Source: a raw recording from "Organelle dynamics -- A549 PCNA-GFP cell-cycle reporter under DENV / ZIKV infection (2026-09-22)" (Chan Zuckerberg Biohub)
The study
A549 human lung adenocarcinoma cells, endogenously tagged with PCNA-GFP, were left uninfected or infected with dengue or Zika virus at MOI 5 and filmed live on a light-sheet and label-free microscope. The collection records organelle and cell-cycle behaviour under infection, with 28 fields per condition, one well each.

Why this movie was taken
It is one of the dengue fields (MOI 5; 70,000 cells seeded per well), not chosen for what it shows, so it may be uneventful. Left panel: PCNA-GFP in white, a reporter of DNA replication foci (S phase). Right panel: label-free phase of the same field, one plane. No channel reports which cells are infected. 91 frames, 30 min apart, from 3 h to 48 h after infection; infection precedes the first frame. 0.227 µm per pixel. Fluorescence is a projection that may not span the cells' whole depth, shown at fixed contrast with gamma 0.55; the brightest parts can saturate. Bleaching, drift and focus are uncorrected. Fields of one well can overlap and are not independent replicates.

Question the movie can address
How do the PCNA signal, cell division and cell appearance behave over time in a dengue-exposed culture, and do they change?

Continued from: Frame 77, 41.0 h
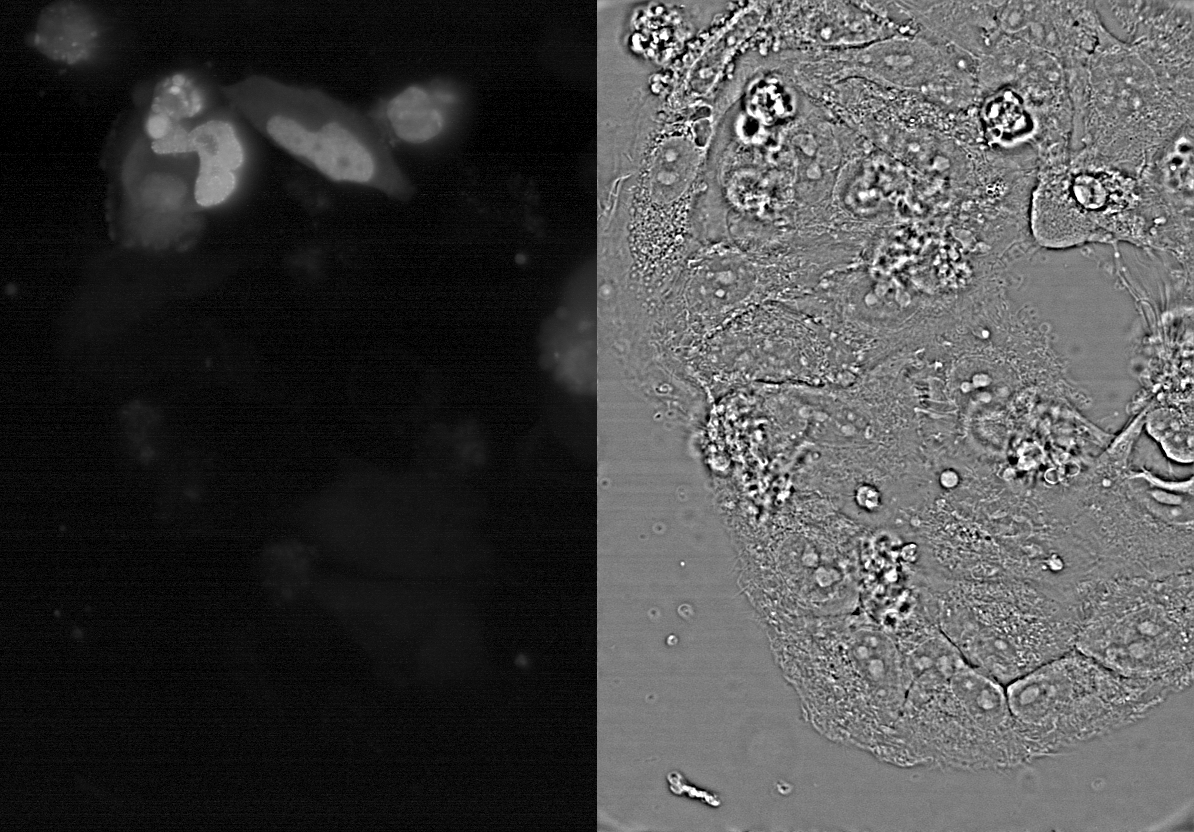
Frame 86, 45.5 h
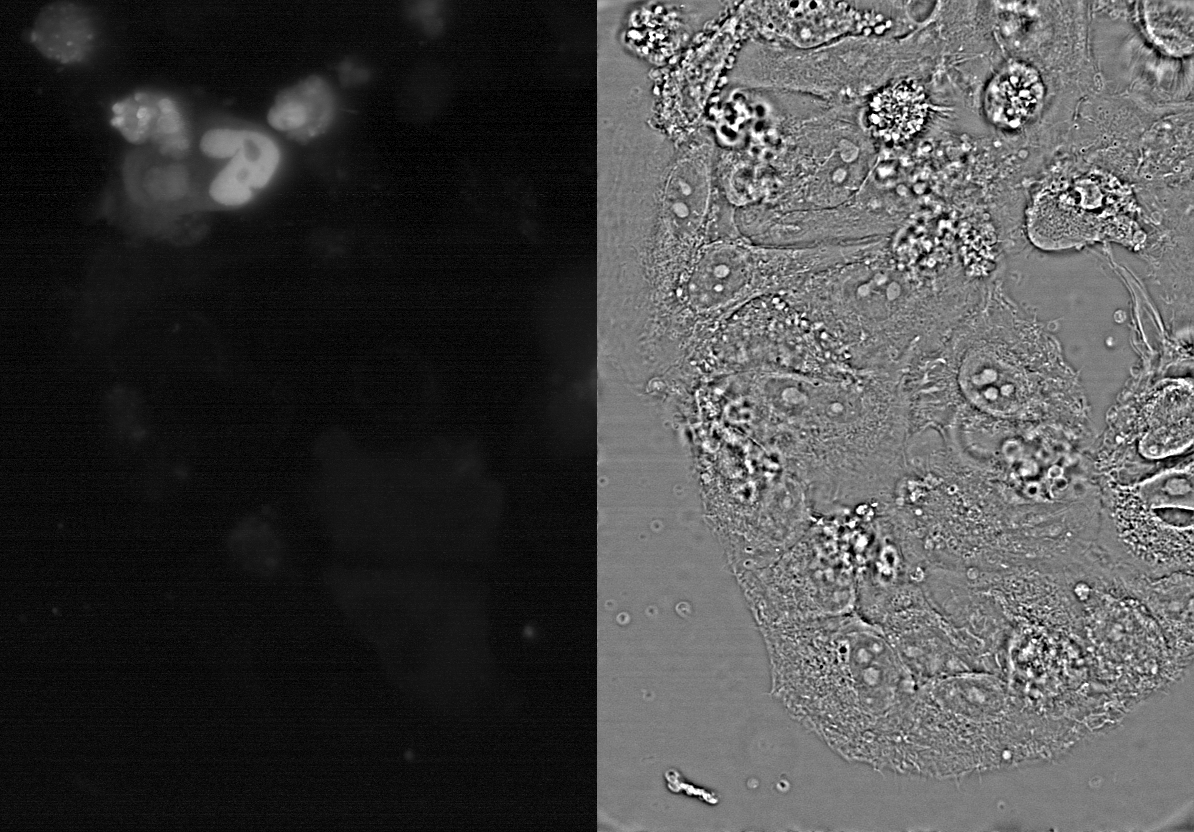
The long-arrested bilobed cell dies without dividing, leaving one intact, strongly tagged nucleus. Its nucleus is smooth at 44.5 h, but by 45.0 h the spread cell has collapsed into PCNA-containing fragments, then a granular ball with retraction fibres. Retained PCNA and no chromosome plate favour apoptosis over mitosis. Death comes about 20 h after its foci vanished, so a prolonged G2-like delay can end in death, but not on the earlier 4-h timetable. The curved survivor stays smooth and undivided 8 h after losing its foci.

To its right, next to an older tagged corpse, fresh blebs appear at 43.5 h and an almost PCNA-free granular ball remains from 44.0 h, probably a newly dead weakly tagged cell. The older corpse is displaced from that spot and leaves focus, so its fading need not mean leakage. The mass at the right-hand edge loses PCNA gradually from about 41.5 to 45.5 h, which fits slow leakage, though movement could contribute.

Among weakly tagged cells, one near the lower border collapses into granules by 45.0 h. Another rounds smoothly at 42.5 h and flattens by 43.0 h, suggesting mitosis. A cell at the right edge is round at 43.5 h, two bodies at 44.0 h and flat by 44.5 h, probably a division. Cycling therefore persists alongside death; neither can be assigned to dengue.

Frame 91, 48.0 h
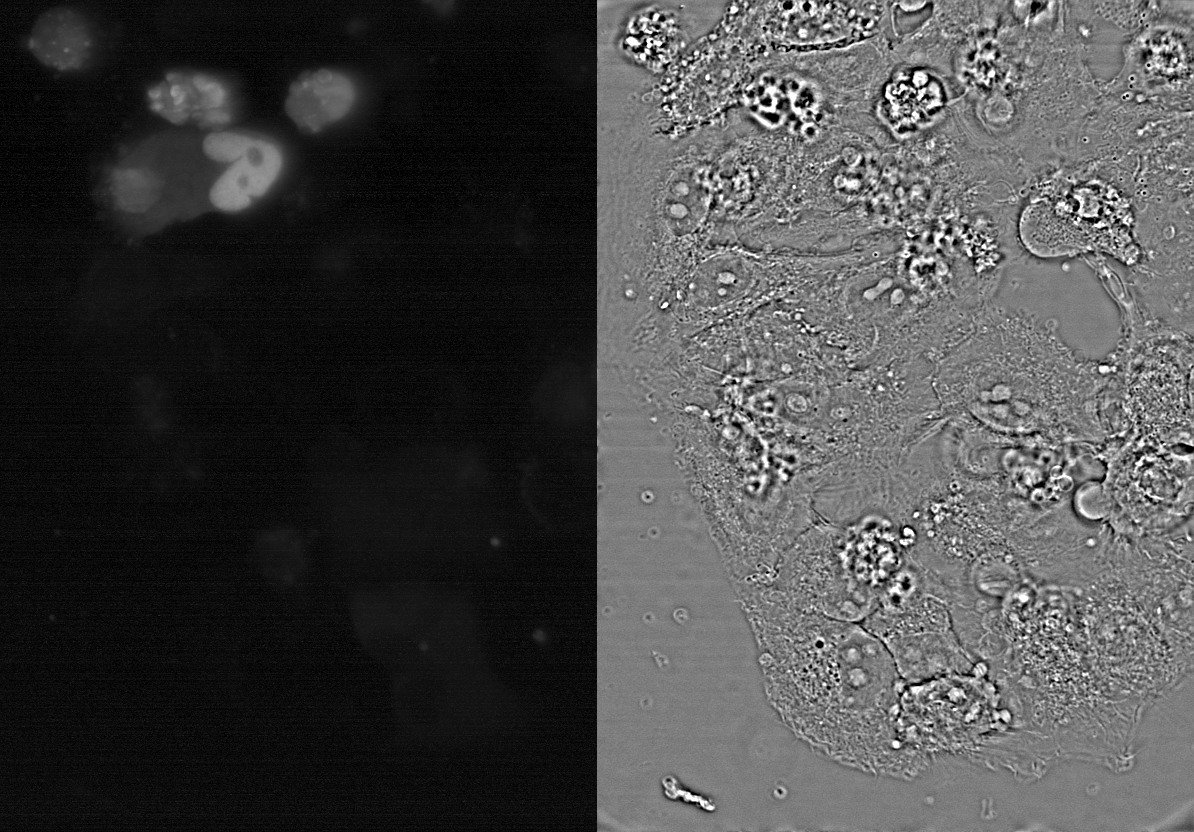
The last intact, strongly tagged cell remains alive but undivided, about 10.5 h after losing its foci. Its bent nucleus keeps smooth PCNA around dark nucleoli, so delay or arrest in a G2-like state remains likely, though one uninfected cell in this experiment waited as long. The granular body beside it, faintly PCNA-positive, is probably its dead sister's remnant in contact with it; engulfment cannot be shown. The bilobed cell never respreads, confirming its death.

The daughters of the right-edge division stay flat. A different weakly tagged cell, at the same edge but closer to the free space, draws in its margin by 47.5 h and is rounded and granular with a large blister at 48.0 h, probably dying. The granular ball beside the bilobed corpse breaks into larger blebs from 46.0 h, further decay of a cell already dead. A weakly tagged cell at the lower margin contracts abruptly between 47.5 and 48.0 h, with blebs at its border, probably early death, though no later frame can test this.

Of six strongly tagged cells followed after the 9 h divisions, five died and none divided again. This exposed culture moved from cycling toward death before division. Tagged cells in uninfected fields of this experiment kept dividing, but assigning the difference to dengue needs an infection marker and replicate wells.

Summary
PCNA clamps load onto replicating DNA as foci and leave when copying ends, while mitosis disperses PCNA through the cell. Early on, the exposed A549 cells ran this cycle normally. Two S-phase cells present at 3 h lost their foci by 7.0–7.5 h and divided at 9.0–9.5 h, and two G1 neighbours began replicating at 7.5 and 10.5 h. Three of the four daughters later replicated too, two of them from 14–15 h. Weakly tagged cells divided repeatedly.

From 20 h, cells began collapsing into blebbing, granular masses, probably by apoptosis. Of the six strongly tagged cells followed after 9.5 h, five died (one by 21.5, one by 23.0, two by 26.5 and one by 45.0 h). Four of these had replicated; the fifth never showed foci. The sixth finished visible replication by 37.5 h and was alive but undivided at 48 h. Weakly tagged cells kept dividing until about 44 h while others died among them, and the survivors spread into a more continuous sheet.

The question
The movie answers this partly. It clearly shows change: foci and nuclear reimport at 10.5 h, the first fragmented nucleus and granular corpses at 21.5 h, corpses beside a replicating, deformed nucleus at 33.5 h, and one intact bright nucleus among many corpses at 48.0 h. Replication itself was not blocked, since new S phases began after 10 h. In strongly tagged cells the failure came mostly after replication. Division persisted among weakly tagged cells, so there was no culture-wide arrest. Three uninfected fields of another well, sampled every few hours, look different: tagged cells, some equally bright, kept dividing to 48 h and corpses did not accumulate. That weakens tag or light sensitivity as the sole cause. A second dengue field also accumulated corpses, mostly after 33 h. The contrast fits an effect of infection, but infection is unmarked, each condition is one well, and the six bright cells are related or neighbours, so dengue is not proven as the cause.

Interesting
1. Cells died between replication and mitosis. The first two divided about 1.5–2 h after losing foci; three later cells died after 3.5–4.5 h and one after about 20 h. In the uninfected fields most cells took about 2–4.5 h over this step, so the three early deaths show no G2 delay. The 20-h cell and the survivor (over 10 h) were delayed, but one uninfected cell also stayed undivided for 10.5 h. The timing is firm, the G2 identity moderately so. Test with a FUCCI or cyclin B1 reporter, γH2AX staining and Chk1 or Wee1 inhibition, in infected and control cells.

2. Daughters of the 9 h divisions rebuilt nuclear PCNA slowly, and several nuclei became lobed or curved (21.5, 33.5 h). Both also occur in the uninfected fields, in cells that go on to replicate and divide, so neither marks infection. Mis-segregation, lamina weakness or crowding could shape the nuclei. Test with histone and lamin reporters plus a nuclear-import reporter.

3. The bilobed cell lost its foci by 18.5 h, regained them by 22.5–23.0 h and lost them again by 24.5 h. Its sister's foci stayed sharp in the same frames up to 22.0 h, so field-wide defocus does not explain the first loss. Replication may have paused under stress, but weak foci could have been missed as the nucleus changed shape. Confidence is moderate. Test with sequential EdU/BrdU pulses, RPA imaging and full-depth stacks.

